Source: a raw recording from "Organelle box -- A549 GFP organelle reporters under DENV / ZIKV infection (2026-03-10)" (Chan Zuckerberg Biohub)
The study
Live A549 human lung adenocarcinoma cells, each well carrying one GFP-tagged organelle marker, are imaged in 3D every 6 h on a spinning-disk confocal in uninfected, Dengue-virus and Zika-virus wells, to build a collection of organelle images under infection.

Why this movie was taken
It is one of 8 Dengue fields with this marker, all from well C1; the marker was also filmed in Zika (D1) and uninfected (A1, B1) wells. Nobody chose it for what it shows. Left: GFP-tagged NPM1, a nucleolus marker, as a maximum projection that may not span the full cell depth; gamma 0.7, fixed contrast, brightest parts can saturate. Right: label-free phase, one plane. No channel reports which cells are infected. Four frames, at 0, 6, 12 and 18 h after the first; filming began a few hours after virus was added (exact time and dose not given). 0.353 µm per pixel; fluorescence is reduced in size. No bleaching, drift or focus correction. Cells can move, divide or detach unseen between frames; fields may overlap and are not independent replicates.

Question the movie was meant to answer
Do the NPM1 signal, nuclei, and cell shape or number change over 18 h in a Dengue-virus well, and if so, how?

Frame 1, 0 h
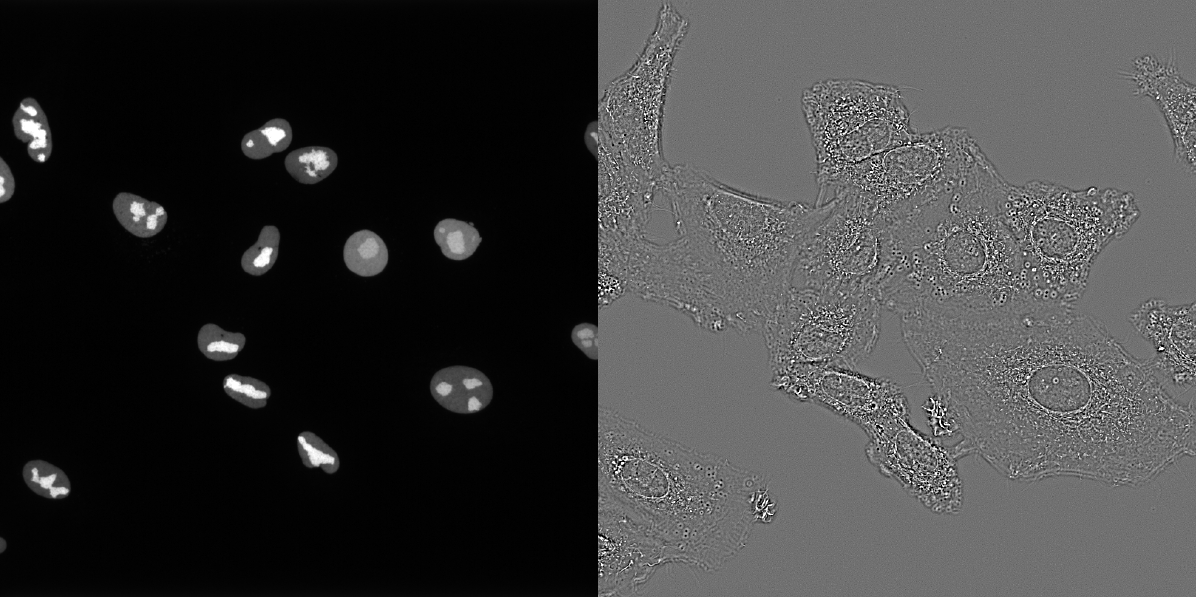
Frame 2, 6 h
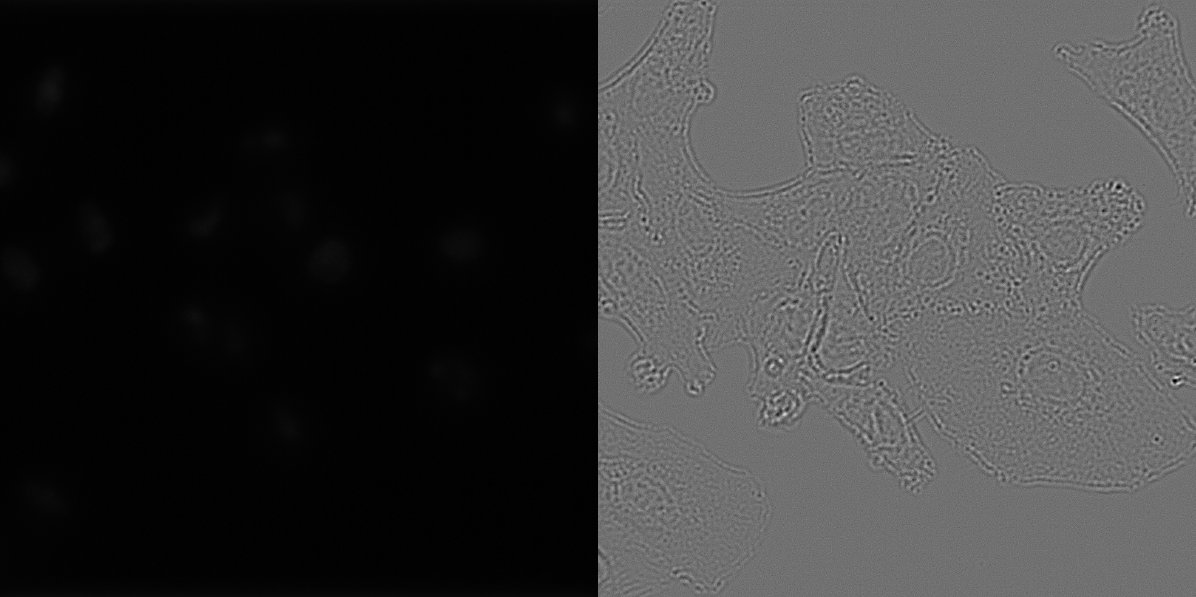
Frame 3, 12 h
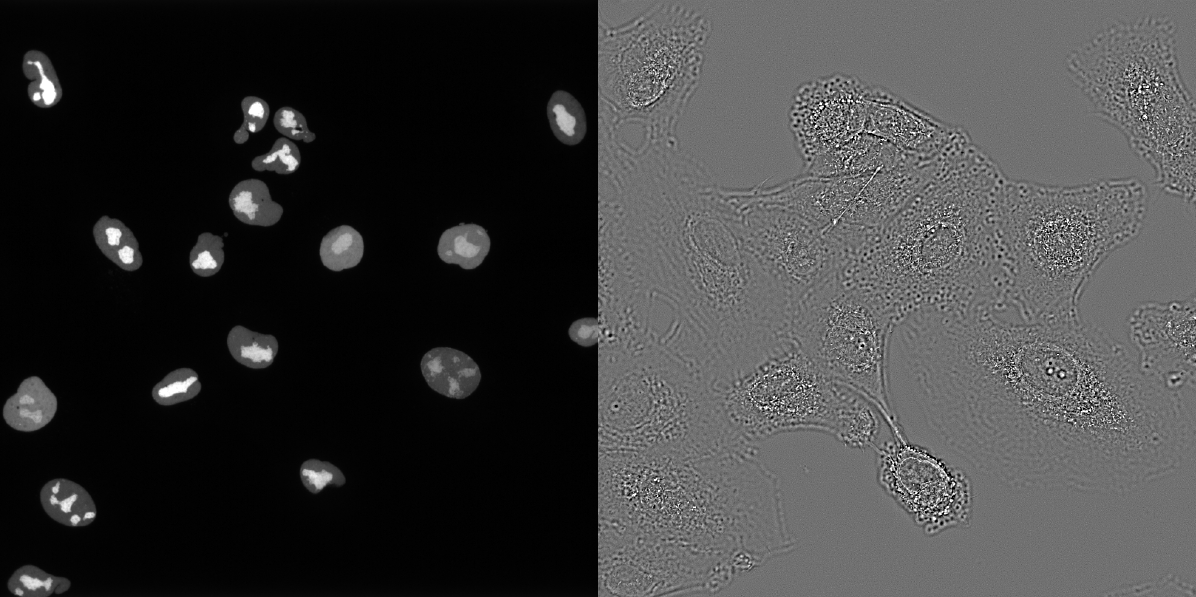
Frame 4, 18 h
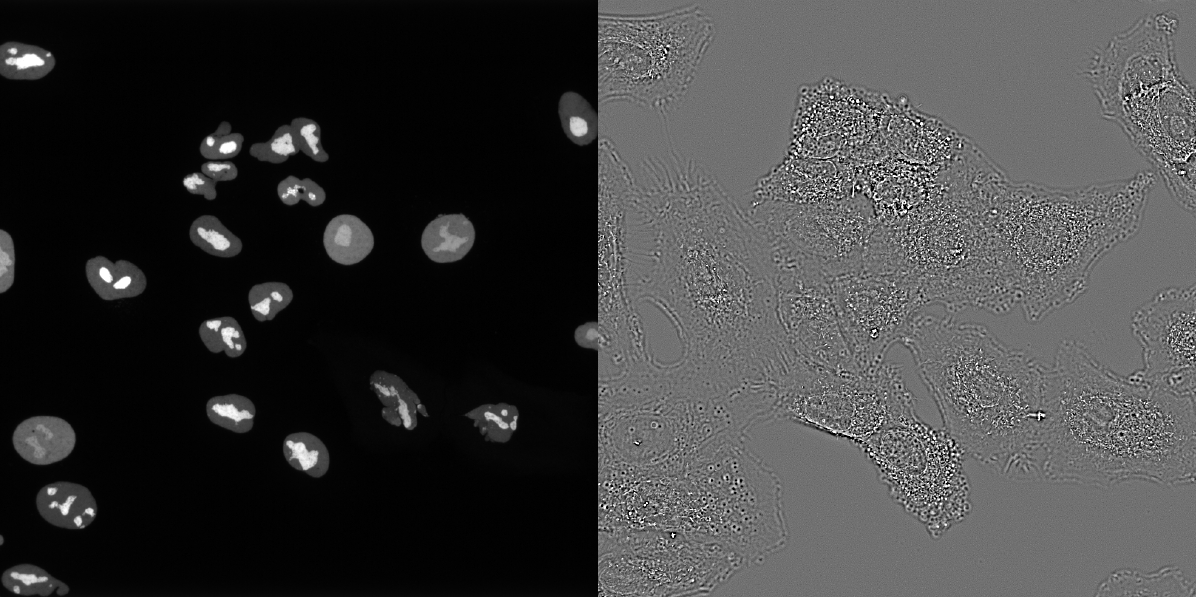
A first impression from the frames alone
Cluster of small budded nuclei roughly doubles in 6 h, around a nucleus-free centre. Frames: two ordinary-sized nuclei sit in this part of the cluster at 0 h. At 12 h there are three small nuclei with narrow buds, and at 18 h about six small, lobed nuclei that flank an empty centre. Phase borders seem to outline fewer cells than nuclei. The large nucleoli stay in the main bodies, and the buds hold NPM1 only at nucleoplasmic level. No cytoplasmic NPM1 haze is seen here, unlike around the probable recent daughters elsewhere in the field. Inference: multipolar or failed division, amitotic-like nuclear splitting, a multinucleate cell with nuclei around a shared centrosomal region, or simple piling up of migrating cells. Uninfected fields also contain lobed nuclei, so dengue is not implied.

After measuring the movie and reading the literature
Small lobed nuclei double; cause not settled
In one field of a dengue-virus well, three small budded nuclei at 12 hours had become about six small, lobed nuclei at 18 hours; crowded cells dividing or moving in explain this best, but splitting of nuclei without cell division is not excluded.

Tests first. Deciding between nuclear splitting and separate cells needs cell borders, total nuclear content and tracking. My border statistic failed its controls, the content test turns on one unassigned nucleus, and tracking leaves several nearly tied histories. Membrane, DNA and 3D tests cannot be run on these movies. The cause therefore remains open.

What is seen is one cluster in one field. Two ordinary nuclei at 0 h are followed by three small budded ones at 12 h and six small, lobed ones at 18 h. The 6 h frame is blurred. Phase images show, by eye, a Y-shaped line among the three nuclei at 12 h and some lines among the six at 18 h. I therefore doubt a single cell with six nuclei, but two pairs have no clear border.

Content points both ways. If only the trio contributed, area rose 1.77-fold and NPM1 1.60-fold, against 1.12 and 1.00 in seven reference nuclei, so splitting alone fails. If the fourth, larger nucleus below joined, the ratios are 1.11 and 1.07, just what splitting predicts. The wider central column goes from 8 to 11 nuclei with NPM1 up 1.21-fold. One apparent division elsewhere raised projected NPM1 1.46-fold, so a maximum projection does not measure volume; overlap and tilt can also mimic small or budded nuclei.

The cluster truly lacks the cytoplasmic haze of recent daughters (1.3-1.4 against 3.6-3.7 grey levels). This argues against very recent division only; in the one other pair followed, haze seemed gone within 6 h.

I favour crowded cells dividing or moving unseen, about 60%, as inference. Without object splitting, buds occur in 10/145 nuclei with no close neighbour and 7/10 with three or more. However, the link is weak in the two uninfected fields (rho 0.03 and 0.20), so crowding alone may not suffice.

At 12-18 h budded nuclei were 31/107 in infected-well fields and 7/65 in uninfected ones (p=0.007), but 17/77 without DENV_15 (p=0.11), and 16/54 against 5/34 at 18 h (p=0.13). Low solidity gave a stronger contrast (40/124 against 3/69), with watershed cuts possible. Repeated nuclei and one well per virus prevent crediting dengue.

The nearest opened paper, PMC5303270, reports extra centriolar foci and multipolar spindles with Zika, and similar phenotypes with DENV-2 in HeLa. The source has no paper. What is new is one unexplained cluster; I score it low.

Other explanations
1) Amitotic-like splitting of interphase nuclei: about 10%. For: four nuclei to six conserves area and NPM1 relative to reference nuclei; the smallest pair (75+80 µm², NPM1 356) equals about one nucleus. Against: not conserved if only the trio contributed; no DNA or lamin label, no split seen.
2) Multipolar or failed division, with at least one binucleate cell: about 25% (may coexist with the best explanation). For: two pairs lack a clear border by eye. Against: none filmed. One cell holding all six round a shared centrosome: about 4%; borders by eye speak against it, but the border test cannot confirm that.
3) Movement only, no division: about 15%; not excluded.
4) Virus contributes to lobing: about 15-20%, cannot tell. Budded at 12+18 h, unsplit objects: infected wells 31/107, uninfected 7/65 (p=0.007); without DENV_15 17/77 against 7/65 (p=0.11); 18 h only 16/54 against 5/34 (p=0.13). With watershed: budded 41/124 against 8/69 (p=0.001); solidity below 0.92 in 40/124 against 3/69 (p=3e-6), and at 18 h 23/64 against 3/36 (p=0.002); at 0 h budded 3/47 against 4/22. Nuclei are repeated and clustered, so p values are too small; one Dengue well, one Zika well, no infection marker.
5) Projection or display: below 5% for the count, though overlap and nuclear tilt could make nuclei look smaller, fused or budded.

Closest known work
Nearest opened: PMC5303270 (passages read). Zika gives extra centriolar foci and multipolar spindles; the abstract says similar phenotypes occur in HeLa with DENV-2. Same: dengue and a possible route to abnormal nuclei. Differs: fixed cells with an infection marker, HeLa/RPE-1/CHME-5/ReN, not A549; no groups of lobed nuclei in the passages read. Left as new: only a single unexplained cluster.
PMC13761373 (passages read): nuclear blebs form mostly within 12 h of mitosis. Differs: no virus, blebs rather than lobed groups.
PMC13672370 (passages read): mitotic slippage, not cytokinesis failure, gives lobed nuclei in RPE-1. Differs: tetraploid cells; ploidy is unknown here and the nuclei are small.
PMC13650492 (not opened, abstract opening): nuclear wrinkles increase with density in epithelial cells.
PMC11647624 (not opened, abstract opening): vimentin and lobed cancer nuclei.
PMC10766649 (passages read): SUN2 in flavivirus replication, including A549; no nuclear-shape statement in the passages returned.
PMC10754076 and PMC8699624 (opened): no match for the nuclear-shape words searched.

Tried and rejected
Border statistic between neighbouring nuclei: 95th percentile of random spots or above in 2 of 4 cluster pairs at 12 h and 2 of 7 at 18 h, but failed controls (visibly separate daughters only 67th, another separate pair 88th, a large apparently binucleate cell 100th), so discarded. First haze ring, threshold too high, missed visible daughters; replaced. Summed NPM1 as proof: depends on the unassigned fourth nucleus. Least-displacement identity: nearly tied. Crowding with watershed objects: splitting may create false buds; repeated unsplit. 6 h frame: out of focus. Not possible here: 3D volume, DNA, membrane, lamin, centrosome or dengue label, finer time steps.

